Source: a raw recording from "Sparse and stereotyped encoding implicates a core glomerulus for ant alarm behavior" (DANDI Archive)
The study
The authors image odour-evoked calcium responses in the antennal lobe, the brain's first smell centre, of living clonal raider ants (Ooceraea biroi). They ask how alarm pheromones are represented across its glomeruli, and how alike this is between individuals.

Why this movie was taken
It is one of many recordings in which different ants receive alarm pheromones, general odorants or paraffin oil (negative control); it was not chosen for what it shows. Here a worker 97-104 days into adulthood receives 3% 6-methyl-5-hepten-2-one, an alarm pheromone, from 2.3 to 7.3 s. Olfactory sensory neurons express GCaMP6s (ObirOrco-QF2, 15xQUAS-GCaMP6s; brighter when calcium rises); their axons end in the glomeruli. Two-photon imaging of the right antennal lobe; up is lateral, right anterior, though the picture may be rotated or mirrored. Left panel: fluorescence, dim planes brightened. Right panel: largest dF/F among planes against the first two volumes, black (0% or less) to white (+159%); falls are not shown. Each frame is a maximum projection of 8 of 33 planes (35-140 µm deep, 15 µm apart), so depth is lost. 40 frames, about 1.2 s apart, 0-47.18 s; 0.385 µm per pixel. Sideways shifts were corrected; bleaching and depth drift were not, and movement can cause speckle, patches or bright edges at right.

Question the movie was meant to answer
Does fluorescence in the antennal lobe change around the odour, and if so where, when and for how long?

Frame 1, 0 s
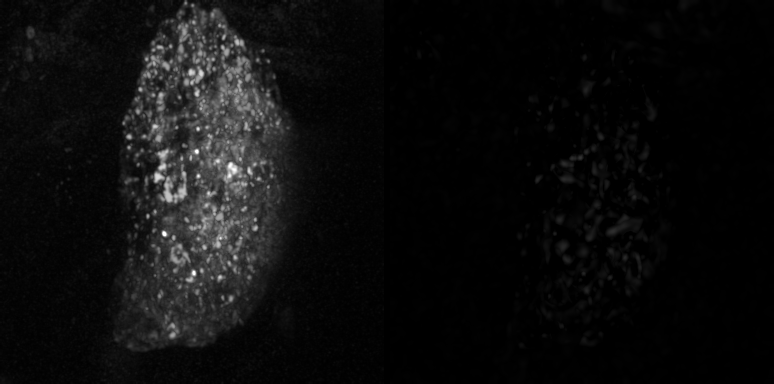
The antennal lobe at rest is packed with the terminals of olfactory sensory neurons, whose cell bodies lie out in the antenna. In insects generally, neurons expressing the same odorant receptor send their axons to the same glomerulus, where they synapse onto projection neurons and local interneurons; clonal raider ants have roughly 500 glomeruli. Only Orco-expressing sensory neurons carry GCaMP6s here, so the signal reports calcium in the input axons, not in their targets. Odour binding to receptor–Orco channels depolarises a neuron, and spikes then open calcium channels in its terminals. The coming pulse of 6-methyl-5-hepten-2-one asks which glomeruli receive that input, and for how long.

Before the odour, the lobe shows diffuse resting fluorescence studded with bright puncta and a few ring-like structures. The puncta are probably indicator-rich varicosities or accumulated GCaMP in this roughly 100-day-old worker, so their brightness need not mean activity. Single glomeruli are hard to outline because planes are projected together. The dF/F map holds only faint, scattered flecks with no glomerulus-sized focus; since this volume is part of its own baseline, they fit noise or slight movement, although weak spontaneous firing cannot be excluded.

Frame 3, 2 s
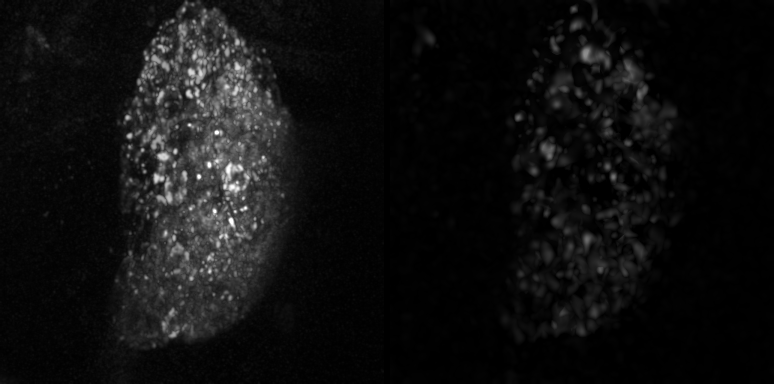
The lobe probably shifted in depth just as the odour period opened, so a sensory response cannot yet be separated from tissue movement. Between 0 and 2 s, different varicosities come into view: a ring-like structure near the lobe's centre becomes clear while another, toward its medial end, fades. This turnover had begun by 1 s, before the odour.

The dF/F map now shows weak, patchy rises across the whole lobe, plus a spot outside it where a faint structure has moved. Odour input should instead fill particular glomeruli, since only neurons whose receptors bind the ketone would load their terminals with calcium. A few broader, softer patches toward the lateral end could be early glomerular input, but this volume starts only about 0.1 s after the nominal onset. It is also the first outside the baseline, so mismatch shows more strongly. Patches that persist and brighten would favour a true response.

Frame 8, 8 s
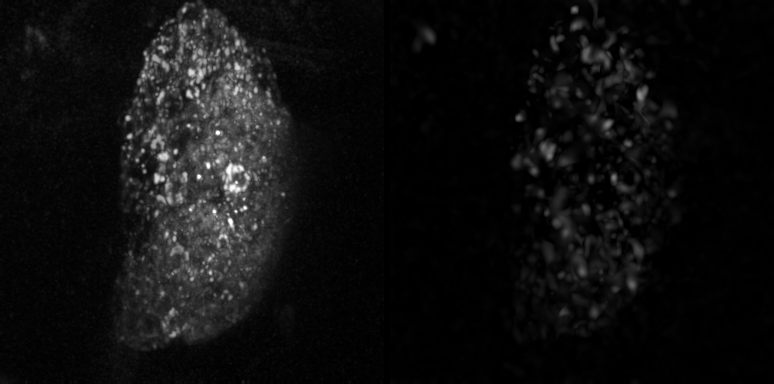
The antennal lobe shows no clear glomerular response during the nominal pulse, but input may only just be arriving. In another recording of this ant, a different alarm pheromone (4-methyl-3-hexanol) began to brighten its glomeruli at about 6 s, well after the nominal onset, so quiet terminals before then say little about whether the ketone is detected. Here the dF/F signal weakens at 5 s, rises across much of the lobe at 6 s, and falls again by 8 s. Varicosities and the central ring-like structure also change in clarity between volumes, which fits the lobe moving in depth. Glomerular input should instead start in a few places and keep growing.

A few broad, soft patches toward the lateral end are strongest at 6–7 s and weaker by 8 s. They could be glomeruli whose neurons detect the ketone, but they were already present at 2 s and dipped at 5 s with the rest of the lobe. I earlier said persistence would favour a response; it is weaker evidence than that, because the spot outside the lobe persists too, as a lasting displacement would predict. Weak input remains possible.

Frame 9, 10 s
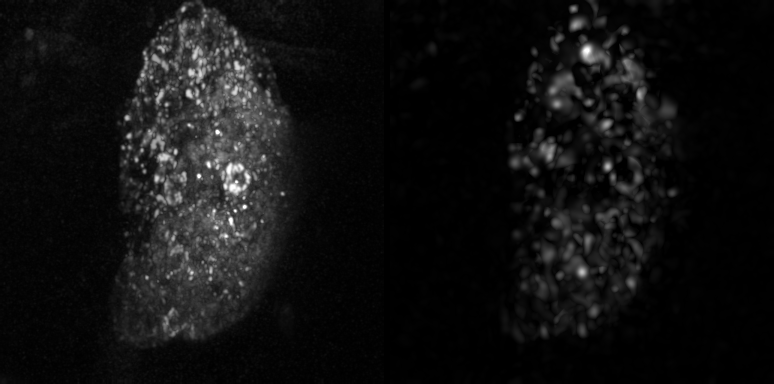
This is when ketone-driven terminals should be near their brightest: in this ant's 4-methyl-3-hexanol recording, the responding glomeruli peaked at about 10 s. Between 8 and 10 s, dF/F rises by about half across the lobe, and two neighbouring soft patches in its lateral part, the broader one toward the posterior side, more than double. The broader patch is about 12 µm across, a plausible size for a glomerulus; the other is only about 5–8 µm across, closer to a cluster of varicosities. Odour that takes seconds to reach the antenna, or lingers there, could be driving their neurons; GCaMP6s decays slowly, but slow decay alone would not produce a new rise.

Movement remains a strong alternative. Both patches had almost this strength at 6–7 s, a compact spot toward the medial end doubles alongside them, and the central ring-like structure shows a partial bright edge. The spot outside the lobe has nearly faded, so the lasting displacement I suggested earlier does not hold there, though depth shifts need not affect all structures alike. The glomeruli that answered 4-methyl-3-hexanol show no comparable rise here.

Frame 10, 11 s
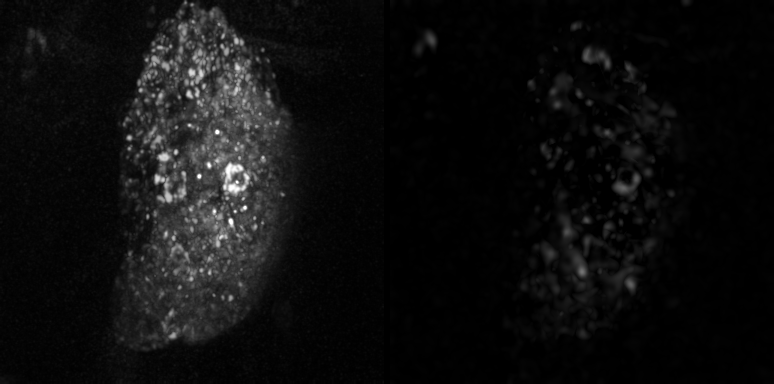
The lateral rise does not hold up as a clear sensory response. Between 10 and 11 s both lateral patches lose over two-thirds of their dF/F, and the signal more than halves across the lobe at the same time. If terminals were clearing calcium after odour input, the fall should be confined to the responding glomeruli and be gradual: in this ant's 4-methyl-3-hexanol recording, driven glomeruli were still close to their peak at this time. A lobe-wide drop within one volume fits tissue returning toward its baseline depth better.

The structures themselves support movement: a second ring-like structure, posterior to the central one, sharpens, and the spot outside the lobe returns. I took that spot's fading at 10 s as favouring calcium; its return removes that argument, since it seems to come and go with position. The central ring behaves differently. It keeps most of its dF/F and becomes a more complete ring while the rest dims, so either calcium has risen in its terminals or it has come into better focus.

Faint remnants persist where the lateral patches were, so weak glomerular input remains possible but is not shown.

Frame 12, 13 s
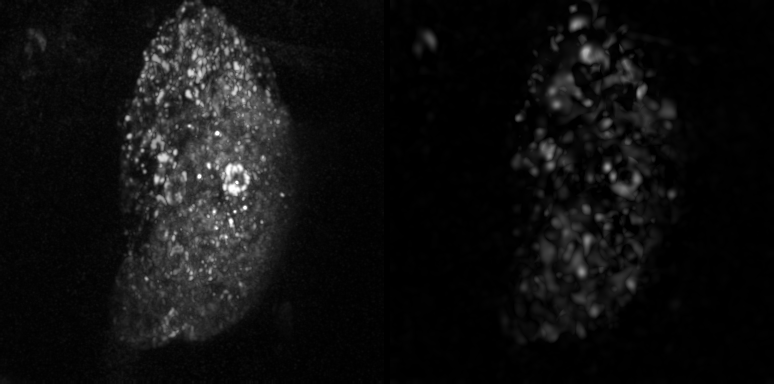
The antennal lobe is most likely moving in depth again, with no response confined to particular glomeruli. Between 11 and 13 s, dF/F nearly doubles from the lateral tip to the medial end. Timing alone does not exclude odour input, since driven terminals in this ant stayed bright well beyond 13 s with 4-methyl-3-hexanol; the extent does, because a single ketone should load the glomeruli of its own receptors, not nearly the whole lobe. The resting structures change too: the posterior ring-like structure loses definition, as expected if other tissue enters the sampled planes.

The two soft lateral patches stay weak at 12 s and return brighter at 13 s, as does the spot outside the lobe. This repeated coming and going fits displacement better than calcium clearance from terminals. Muscle contraction or haemolymph pumping may be shifting the brain, but that is a guess.

The central ring grows more steadily, gaining dF/F in both volumes and brightening slightly in fluorescence. It is therefore the better candidate for ketone-driven calcium, although a slow change in its depth would look the same. Spontaneous firing or lingering ketone in the lateral patches cannot be excluded.

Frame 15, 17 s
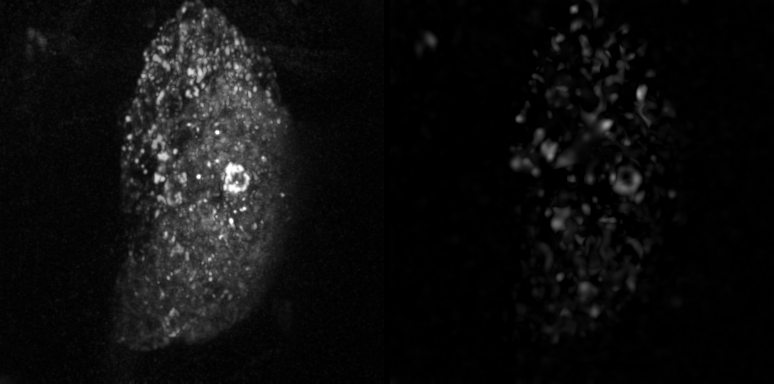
The antennal lobe seems to hold one displaced position for a few seconds and then shift again, with no sensory response that can be tied to the odour. The lobe-wide dF/F rise grows slightly to 15 s, largely persists at 16 s, then halves by 17 s. The two lateral patches follow the same course and almost vanish in that last volume. Terminals clearing calcium should dim more gradually through GCaMP6s, so tissue leaving the sampled planes explains this better.

As the rest fades, the central ring changes from a partial bright edge to a complete ring. Its fluorescence stays level and its dF/F slips only modestly, so it is spared rather than newly brightened. It is about 13 µm across and probably a glomerulus with varicosities around its rim: glomeruli that answered 4-methyl-3-hexanol in this ant were beaded rings of similar size. Its sparing could mean raised calcium, which would fit the time when odour-driven terminals are still active, or a small lasting change in how the ring is centred in its plane. The spot outside the lobe persists while the lateral patches disappear, so it is a poor guide to displacement within the lobe, and I leaned on it too heavily earlier.

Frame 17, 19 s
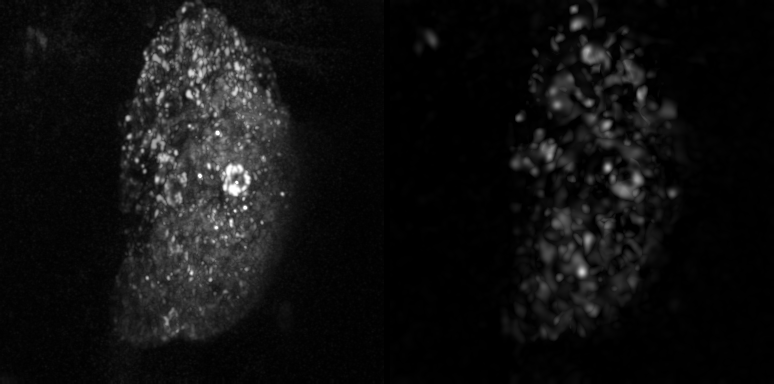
The antennal lobe appears to pass close to its baseline position and then shift again, still with no sensory response tied to the odour. At 18 s dF/F falls to a low level across most of the lobe, then by 19 s rises again from the lateral tip to the medial end, about 12 s after the nominal pulse ended. Both soft lateral patches vanish and return with this swing, in step with tissue that has no reason to share their receptors, which weakens the case that they are ketone-responsive glomeruli.

The central ring is the exception, staying raised while the rest collapses. Sustained calcium in its terminals could do this: with 4-methyl-3-hexanol, this ant's responding glomeruli also brightened as rings and were still well above rest at this time, so a ring-shaped gain is no argument against activity. Against it, the gain becomes concentrated on the medial rim by 19 s and the ring's varicosities change appearance, and its first brightening came at 1 s, before the odour. A slow change in the ring's depth remains an equal alternative.

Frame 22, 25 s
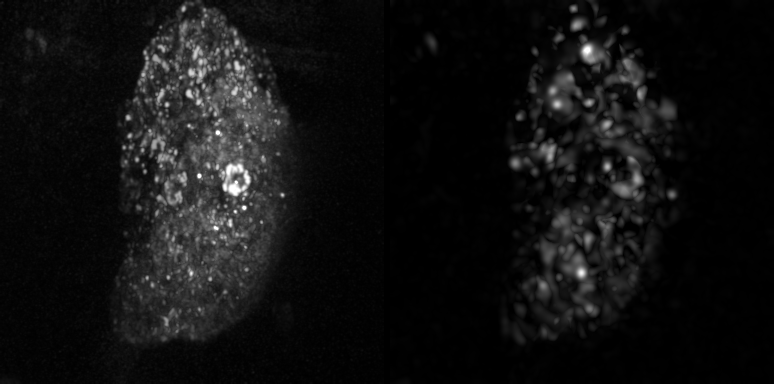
The antennal lobe holds a displaced position, with its sensory terminals still showing no response tied to the odour, now up to about 18 s after the nominal pulse ended. From 19 to 25 s nearly the same mosaic of raised dF/F persists from the lateral tip to the medial end, including the bright medial rim of the central ring. Sustained calcium in so many unrelated glomeruli is less likely than a lasting mismatch with the baseline volumes.

The two lateral patches do fluctuate: they brighten by 21 s, dim at 23 s and recover at 24–25 s. A compact spot in the medial half dips with them, while the central rim and a second, more medial spot hardly change. So shared a drop and return, in places that need not share receptors, and so fast for GCaMP6s, makes local deformation or tilt likelier than brief firing. The patches' bright cores, only about 4–6 µm across, resemble varicosity clusters more than evenly driven glomeruli.

The central ring has stopped growing but shows no decline, whereas glomeruli driven by 4-methyl-3-hexanol in this ant had fallen to about half of their peak by 25 s.

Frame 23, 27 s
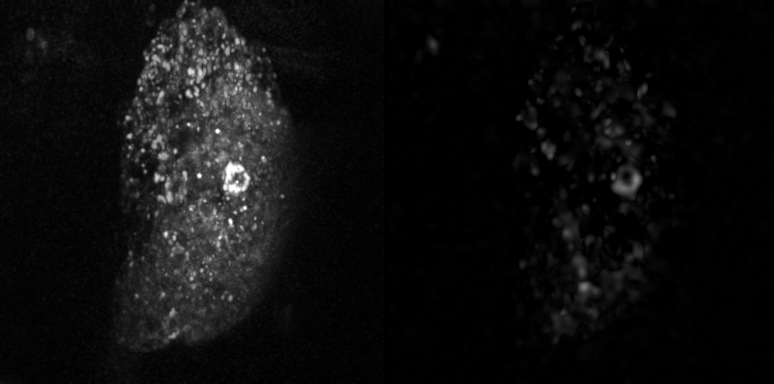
The antennal lobe has most likely swung back toward its baseline position. Between 25 and 27 s, dF/F falls by about two-thirds from the lateral tip to the medial end, and both lateral patches lose their bright cores together. So abrupt a fall in so many unrelated glomeruli is faster than GCaMP6s would normally report terminals clearing calcium. The varicosities also change their arrangement, as expected when different tissue enters the sampled planes.

The central ring again behaves differently: its partial rim becomes a complete ring in dF/F and keeps most of its strength, much as at 17 s when the rest of the lobe last dimmed. This repeat suggests the lobe is revisiting a similar position, one that is close to baseline but not identical. Because the ring stays raised even when surrounding tissue lies near its baseline position, raised calcium there remains possible. It shows no decline about 19 s after the pulse, however, so a lasting change in the ring's own depth is at least as likely.

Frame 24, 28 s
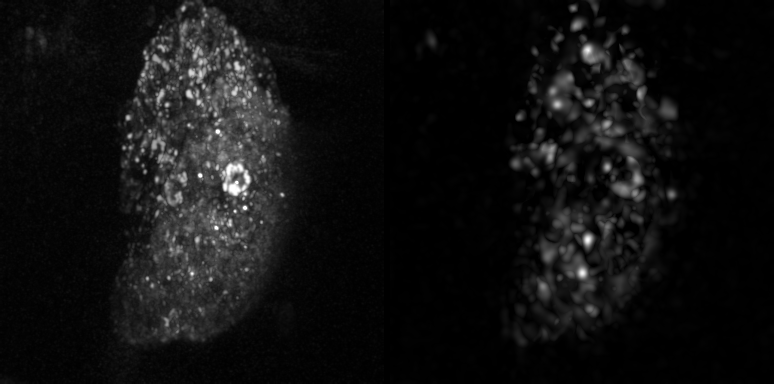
The antennal lobe has most likely shifted away from its baseline position again, and its sensory terminals still show no response that can be tied to the odour. Within one volume, about 21 s after the nominal pulse ended, dF/F rises from the lateral tip to the medial end. GCaMP6s can brighten this quickly, so speed alone does not exclude calcium entry, but one ketone should not recruit so much of the lobe this late. The resting structures change as well: lateral varicosities look more irregular, and the central ring breaks into separate beads in fluorescence.

Both lateral patches regain their compact bright cores, while the central ring's dF/F goes from a complete ring back to a partial rim on its anterior and medial sides. This pairing, seen at 19–25 s too, supports the idea that the lobe alternates between similar positions. Spontaneous firing in the cores remains possible.

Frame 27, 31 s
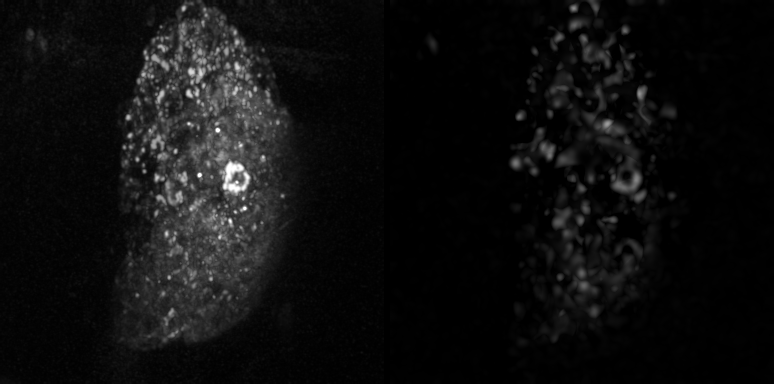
The antennal lobe has most likely swung back toward its near-baseline position again, as at 11, 17–18 and 27 s, and its sensory terminals still show no response tied to the odour. From 28 to 30 s the displaced pattern holds and strengthens slightly. Within the next volume, about 24 s after the pulse ended, dF/F halves across the lobe. Both lateral patches lose their bright cores and two compact medial spots fade with them, a sharper shared fall than calcium clearance reported by GCaMP6s would normally give. The varicosities rearrange too, with more beads emerging in the medial half.

The central ring again becomes complete in dF/F as the rest dims, as at 17 and 27 s. This recurrence ties its shape to lobe position, although its strength falls much less than that of the patches. Some posterior spots also fall less than the patches do, so displacement is probably uneven. The lobe's resting pattern matches the baseline less well than on earlier visits, as if a slow drift were adding to the quick swings.

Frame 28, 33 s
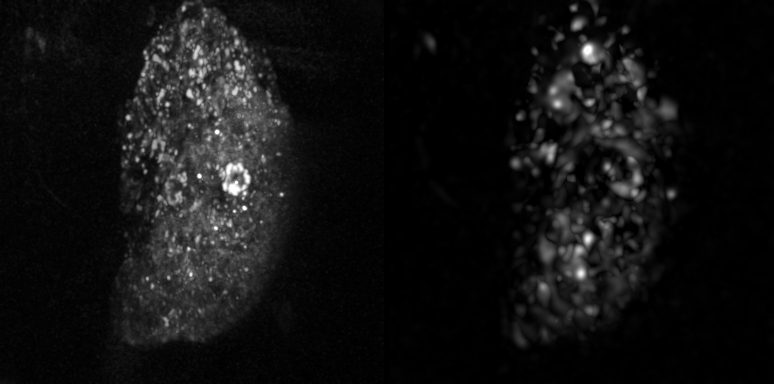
The antennal lobe has most likely jumped away from its near-baseline position again, about 25 s after the pulse ended, and its sensory terminals still show no response tied to the odour. Within one volume, dF/F rises from the lateral tip to the medial end. Both lateral patches regain compact bright cores and two medial spots return with them, while the central ring goes back from complete to a partial anterior and medial rim. The same combination appeared at 28 s, which better fits tissue revisiting a position than separate receptor types firing together again. A faint strand posterior to the lobe also emerges, suggesting that surrounding tissue moves too.

The near-baseline visits at 11, 17–18, 27 and 31 s are brief and unevenly spaced. Intermittent muscle contraction could cause this, but that is a guess, and volumes every 1.2 s could disguise a faster rhythm. The posterior spots swing less than the patches, so displacement is probably uneven; spontaneous calcium in the cores remains possible.

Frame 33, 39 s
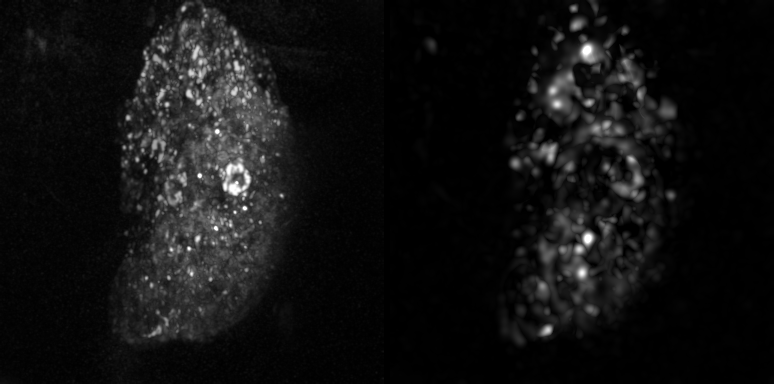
The antennal lobe most likely makes another brief, uneven movement at 36 s, and its sensory terminals still show no response tied to the odour. The displaced pattern holds until 35 s. Then the medial half rearranges for one volume: the more medial of its two compact spots disappears and returns by 38 s, too fast for ordinary calcium clearance through GCaMP6s. The lateral patches keep their bright cores and the central ring stays partial, so this is not another full near-baseline visit. Because planes are scanned in turn, a twitch during part of the volume could disturb only some depths, but local deformation is also possible.

One change outlasts the twitch. At the medial end, an elongated structure brightens in fluorescence, and a compact dF/F spot appears on it at 35 s, strengthens by 36 s and remains at 39 s. Spontaneous calcium entry into those terminals is possible, but about 28 s after the pulse a local shift bringing them into a sampled plane seems at least as likely.

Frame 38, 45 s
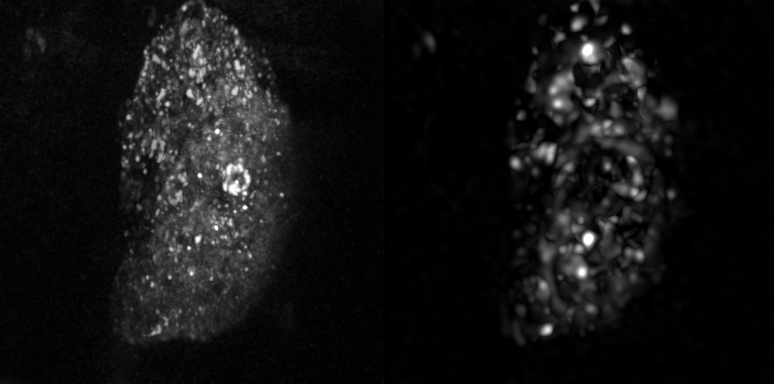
The antennal lobe holds one position, and its sensory terminals still show no response tied to the odour, up to about 38 s after the pulse ended. From 39 to 45 s the same dF/F mosaic persists with only slight flicker: the lateral patches keep their compact cores, the central ring its partial rim, and both medial spots stay bright. No near-baseline visit interrupts it. The mosaic reaches its greatest strength of the recording at 40–41 s and stays near it.

This state has filled most of the recording since 19 s, so the first two volumes may have caught a less usual position. Raised dF/F would then largely reflect an unrepresentative baseline, not terminals newly filled with calcium. Slow drift probably adds to it: the mosaic has strengthened gradually since about 20 s, while the ring-like structure posterior to the central one has lost about a quarter of its fluorescence since the start. Calcium left by a 5 s pulse should be declining by now.

The spot at the medial end has also held since 36 s. Its steadiness fits a lasting local shift, though tonic firing in those terminals could look the same.

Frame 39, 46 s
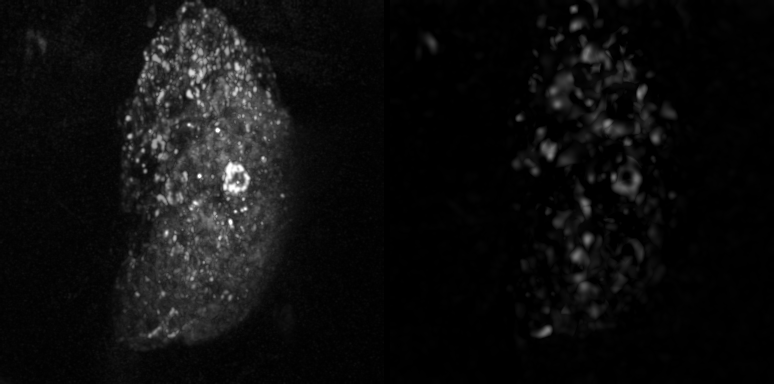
The antennal lobe has most likely slipped briefly back toward the position it held during baseline, about 39 s after the pulse ended. Its sensory terminals still show no response tied to the odour. Within one volume, dF/F falls by about 60% from the lateral tip to the medial end: the lateral patches keep only dim remnants of their cores, and both medial spots fade sharply. So large a shared fall is faster than GCaMP6s would normally report terminals clearing calcium. The varicosities rearrange too, with many fine beads emerging in the medial half.

The central ring again becomes complete in dF/F, as at 17, 27 and 31 s, and falls much less than the rest. The arrangement of varicosities resembles the visits at 27 and 31 s more than it does the baseline itself, so the lobe seems to revisit a position that has itself drifted slowly since the start.

At the medial end, several thin strands appear, perhaps axons, and the dF/F spot there dims and lengthens but survives. A lasting local shift would explain that; tonic calcium in those terminals remains possible.

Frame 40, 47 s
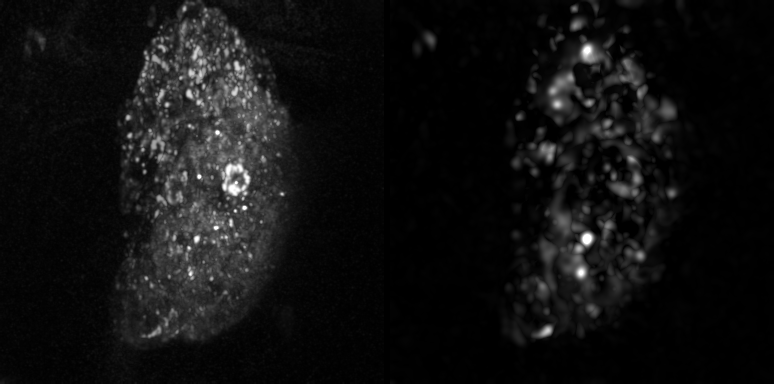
The antennal lobe has most likely returned most of the way to its usual position, about 40 s after the pulse ended, so the excursion at 46 s lasted only about one volume. dF/F rises again from the lateral tip to the medial end. The lateral patches regain their compact cores, the central ring goes back to a partial, mainly medial rim, and both medial spots return strongly, each matching a bright varicosity-sized punctum in the resting fluorescence. That fits indicator-rich varicosities re-entering the sampled planes better than many receptor types firing together, though spontaneous calcium in single puncta remains possible. The spot at the medial end survives both shifts, so it is either a lasting local displacement or tonic activity.

Fluorescence therefore changes repeatedly across the lobe, but no glomerulus rises and decays as expected of odour input. In this ant's 4-methyl-3-hexanol recording, three clear foci brightened from about 6–7 s, peaked near 10 s and halved over the next 5–15 s; none of those sites does so here. My "no response" should read "none separable from movement". The central ring, which grew between about 8 and 19 s and stayed raised through every swing, remains the best candidate. With a probably unrepresentative baseline, slow drift and this much movement, weak ketone-driven input could be hidden, so this recording does not show that the ant failed to smell it.

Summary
Olfactory sensory neurons carry odour signals from the antenna to glomeruli in the antennal lobe. Spikes open calcium channels in their terminals, which GCaMP6s reports as brightening. A ketone should load only glomeruli whose receptors bind it; in published recordings from this species, alarm pheromones activate only a few of about 500 glomeruli [PMC11265976].

Patchy dF/F rises appeared across the lobe at 2 s, weakened at 5 s and rose again at 6 s. Two soft lateral patches strengthened at 10 s, faded by 11–12 s and returned at 13 s. From 19 s a similar mosaic of raised dF/F dominated, strengthening slowly to a maximum at 40–41 s, but it collapsed at 27, 31 and 46 s, much as the rise had at 11 and 17–18 s. At 17, 27, 31 and 46 s the central ring became complete in dF/F while the rest dimmed. Such abrupt, shared changes fit the lobe shifting in depth better than calcium clearance. The first two volumes probably caught a less usual position, and a slow drift was added, so much of the later rise reflects baseline mismatch. The central ring grew from about 8 to 19 s and then stayed raised. A medial-end spot appeared at 35 s and lasted.

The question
The movie answers this only partly. Fluorescence does change, from the lateral tip to the medial end, but no glomerular response can be separated from movement. The window to judge is not the nominal pulse alone: with 4-methyl-3-hexanol in this same ant, three foci, the clearest a ring-shaped glomerulus, began to brighten at about 6–7 s, peaked near 10 s and faded over tens of seconds. Nothing here follows that course, and the sites that answered 4-methyl-3-hexanol show no comparable rise. The lateral patches at 6–7 and 10 s rise and fall with unrelated tissue.

The central ring is the best candidate for ketone input. Its dF/F grows in the expected window and survives each return toward baseline. In a second recording of this ant with the same ketone it grew similarly, while with 4-methyl-3-hexanol it did not. Against this, it first brightened at 1 s, before the odour, it hardly declined by 45 s, and neighbouring structures drifted in both ketone recordings. A slow depth change is therefore as likely, and no firm location or duration can be given. Weak input could be hidden, so the recording does not show that the ant failed to detect the ketone.

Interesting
1. The lobe seems to alternate between two positions, with brief visits to the rarer one, while both drift slowly. Intermittent muscle contraction or haemolymph pumping could cause the swings. I am fairly confident of the recurrence, not of the cause. Faster imaging with a calcium-independent fluorophore, alongside video of the mouthparts and antennae, would test it.

2. The central ring, about 13 µm across, carries bright beads around a dimmer core. It is probably a glomerulus whose Orco-positive terminals occupy its rim, because a glomerulus that answered 4-methyl-3-hexanol in this ant was also a beaded ring of similar size. Why the ring is so bright at rest is open: tonic firing or dense indicator could explain it. High-resolution stacks with a synaptic neuropil stain would test the layout, and repeated ketone and paraffin-oil trials with depth correction would test whether it responds.

3. Sensory varicosities look coarser laterally and finer medially. Glomerular clusters may differ in terminal structure, or old axons may accumulate indicator unevenly; depth and the brightening of dim planes could also contribute. Confidence is low to moderate. Comparing membrane-tagged and GCaMP-labelled axons in young and old workers would separate these.

